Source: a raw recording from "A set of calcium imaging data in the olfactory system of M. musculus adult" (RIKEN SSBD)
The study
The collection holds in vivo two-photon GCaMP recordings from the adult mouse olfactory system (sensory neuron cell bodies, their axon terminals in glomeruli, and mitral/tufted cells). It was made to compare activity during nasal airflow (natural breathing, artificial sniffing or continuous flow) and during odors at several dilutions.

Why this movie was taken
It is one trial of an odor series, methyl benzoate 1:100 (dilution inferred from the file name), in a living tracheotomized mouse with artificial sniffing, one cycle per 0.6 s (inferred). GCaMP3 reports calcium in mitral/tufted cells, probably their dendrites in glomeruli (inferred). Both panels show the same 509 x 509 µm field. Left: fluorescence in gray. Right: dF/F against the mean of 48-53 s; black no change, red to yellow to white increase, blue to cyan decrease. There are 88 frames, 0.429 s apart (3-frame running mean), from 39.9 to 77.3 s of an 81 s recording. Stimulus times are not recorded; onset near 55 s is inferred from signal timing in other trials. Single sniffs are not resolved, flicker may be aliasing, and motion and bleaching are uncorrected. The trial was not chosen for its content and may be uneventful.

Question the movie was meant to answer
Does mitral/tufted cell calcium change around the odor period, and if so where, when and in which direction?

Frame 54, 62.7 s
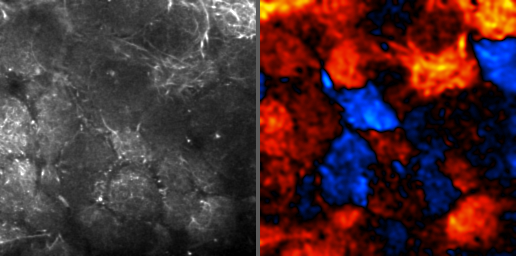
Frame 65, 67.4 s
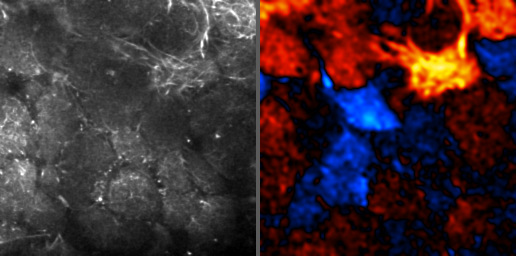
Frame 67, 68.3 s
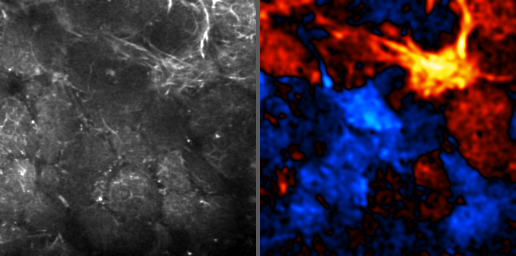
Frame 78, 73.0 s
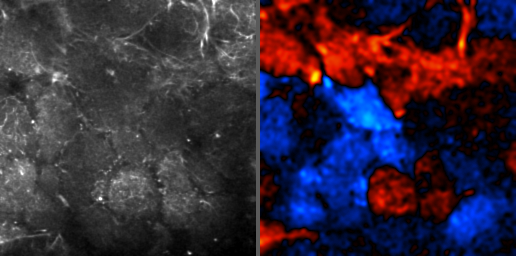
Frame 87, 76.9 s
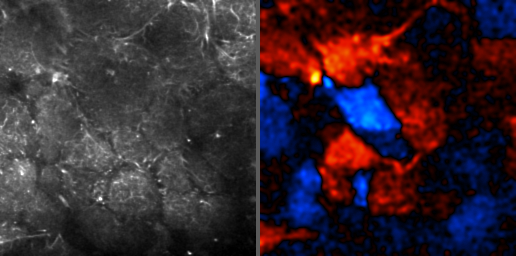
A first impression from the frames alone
Glomerular map inverts within about a second near 67-68 s. The frames show odor-excited glomeruli falling below reference. A small territory that was low during the odor becomes raised at what appears to be the same place, and the suppressed edge glomerulus crosses above reference. The notes report the same step in two repeat trials. Off-responses that differ from on-responses are known in mouse mitral/tufted glomeruli. The near mirror-image sign reversal in single glomeruli suggests a push-pull readout of odor end (inference). Post-excitatory inhibition, adapted sensory axons and release from interneuron control all remain possible.

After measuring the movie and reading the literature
Glomeruli switch together when odor probably ends
In three repeat trials of one mouse, 41 of 75 image patches of the first smell relay changed brightness together within about 1.3 seconds near 67-68 s, probably when the odor stopped; a minority crossed from above to below rest or back, so the pattern is reshuffled, not reversed.

What cannot be tested comes first: there is no valve trace, odor-free trial, changed duration, z-stack or sensory-axon recording. That the step is odor end is therefore an inference, and its mechanism is untested.

Mitral and tufted cells send dendrites into glomeruli, where odor input arrives. The first reader saw the glomerular map invert near 67-68 s. The sudden step is real; the inversion is not general.

Seen. In 3 of 3 trials the field drifts slowly until about 67 s, then changes together, peaking at 67.84 s. 41 of 75 segments step by more than 0.1 in the same direction in every trial, 31 down and 10 up. The 1.3-s width equals the running average, so the true speed is unknown. Among 15 circles I placed by eye, 6 cross their resting level in all trials, and 3 by a strict rule: the round outlying and a left glomerulus fall from about +0.3 to +0.4 to below rest, and the edge glomerulus rises from about -0.25 to between +0.13 and +0.21. The small territory rises at the same pixels, though its suppression had nearly gone. The leading pair reverses inconsistently.

Six other circles do not reverse: two stay up (one is the curved-dendrite glomerulus, which brightens further), two stay down, one returns to rest and one appears only at the step. Odor and post-step maps correlate at 0.38-0.50. Against my reading, this falls to 0.19-0.33 without the brightest region, and 39-43% of strongly changed blocks do have opposite signs. The slope of step against prior level is -0.3, or about -0.65 without that region; return to rest would be -1 and a mirror -2. So the map is partly reset and reshuffled.

Artefacts. Lateral movement is ruled out at the size needed: known shifts are recovered, and a 1-px shift or blur changes circles by at most 0.045. Bleaching cannot raise some glomeruli while lowering others. Puncta contrast falls 4-8%, so a small axial shift remains open. Changing the baseline window leaves the stable classes intact except one circle.

Inferred. Odor offset, about 13 s after onset, is most likely (about 85%). An airflow change is possible. Undershoot could be lingering inhibition or lost sensory drive; rises could be release or rebound.

Known. PMC8474650 reports ON+OFF, OFF, suppressed and polarity-changing mitral/tufted glomeruli; PMC4219419 mitral off-responses; PMC3578271 duration-tracking OFF cells. What remains new is the joint undershoot with rises in suppressed glomeruli, in one field of one mouse. The source paper was not found and may show it.

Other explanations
1. Map-wide push-pull inversion. For: A, K and F reverse in 3 of 3 trials; 39-43% of strong blocks reverse. Against: correlations stay positive and slope stays above -1 even without B; B, G, H, J, L and N do not reverse. About 5%. Push-pull in single glomeruli such as F remains possible; cause untested.

2. Movement. For: no z-stack; fine structure in A changes (r 0.69-0.72); puncta contrast falls 4-8%. Against: no lateral jump, with a working positive control; simulated 1-px shift or in-plane blur changes circles by at most 0.045, against steps of 0.4-0.8 in A and F. In-plane blur is not a true axial shift, so a small axial shift is unlikely but open. About 3% as main cause.

3. Sniff or airflow change at that time instead of, or with, odor end. No airflow trace; not excluded. About 10%.

4. Mechanisms within offset: (a) adapted sensory axons lower tonic drive; (b) lingering local inhibition; (c) release of lateral inhibition in F and E. All untested; opposite steps in neighbours are only a correlation.

5. Bleaching, baseline choice or display. Bleaching cannot raise F, E, B and N while others fall. Using 40-47 s as baseline gives the same stable classes except M. Values come from the gray panel. Detector offset makes amplitudes approximate. About 2%.

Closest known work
NEAREST, opened: PMC8474650. Mouse mitral/tufted glomeruli, GCaMP6f. Of 500 two-photon glomerular output measurements 438 returned to baseline after odor; 28 on and off, 2 off, 2 off increase then suppression, 9 suppressed, 18 polarity change across repeated presentations; sensory input 2/103 suppressed. Same: M/T glomerular output with ON+OFF, OFF and suppressed types. Differs: 3-s pulses and other odors; the passages read do not describe many glomeruli undershooting rest together, or odor-suppressed glomeruli rising above rest at offset. Left as new: only that combination, for a long odor, in one field of one mouse.

PMC4219419 (opened): occasional mitral-cell off-responses; none in almost 1000 tufted cell-odor pairs. Single cells, no offset map.
PMC3578271 (opened): juxtaglomerular OFF and INHIBITED cells; OFF latency follows duration, the control missing here. Different cell class.
PMC6397952 (opened): M/T cells responding to concentration increments or decrements; spike recordings per sniff.
PMC8059884 (opened): M/T suppression nearly always with reduced glutamate signal; mechanism, not offset.
PMC3610170 (opened): apparent offset responses in awake mice tied to sniff bursts.
PMC11908152 (opened): excited and suppressed M/T glomeruli; offset not treated in the passages read.
PMC5719977 (opened): mitral-cell adaptation; no offset result in the passages read.
PMC3761593: tried from memory, not in the collection; unverified lead.

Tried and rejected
- The first dF/F version had a constant in the denominator only, biasing values down by about 0.03-0.1. Corrected; amplitudes and counts reported come from those. Peak step timing is from a check. The 0.98-0.99 repeat value is little affected (inference).
- The raw ON/OFF correlation of 0.4-0.5 as sole evidence against inversion: weakened, because it falls to 0.19-0.33 without region B. The rejection now rests on the sign of correlation, slope and class counts together.
- Segment counts find only 1 of 75 down-to-up units, because clusters merge borders; pixel area is 3-4%.
- Reversal of the leading pair: not consistent (1 of 3 and 2 of 3 trials).
- Can processing have made it? The 3-frame running mean sets the apparent 1.3-s width and can blur onset order, so I make no claim about order or speed below 1.3 s. It cannot create a lasting opposite-sign change. Slow scanning can alias sniffs into flicker, but the step outlasts it by seconds. The excerpt ends at 77.3 s, so the end of H's and J's late rise is unseen. One focal plane: axial change not excluded.

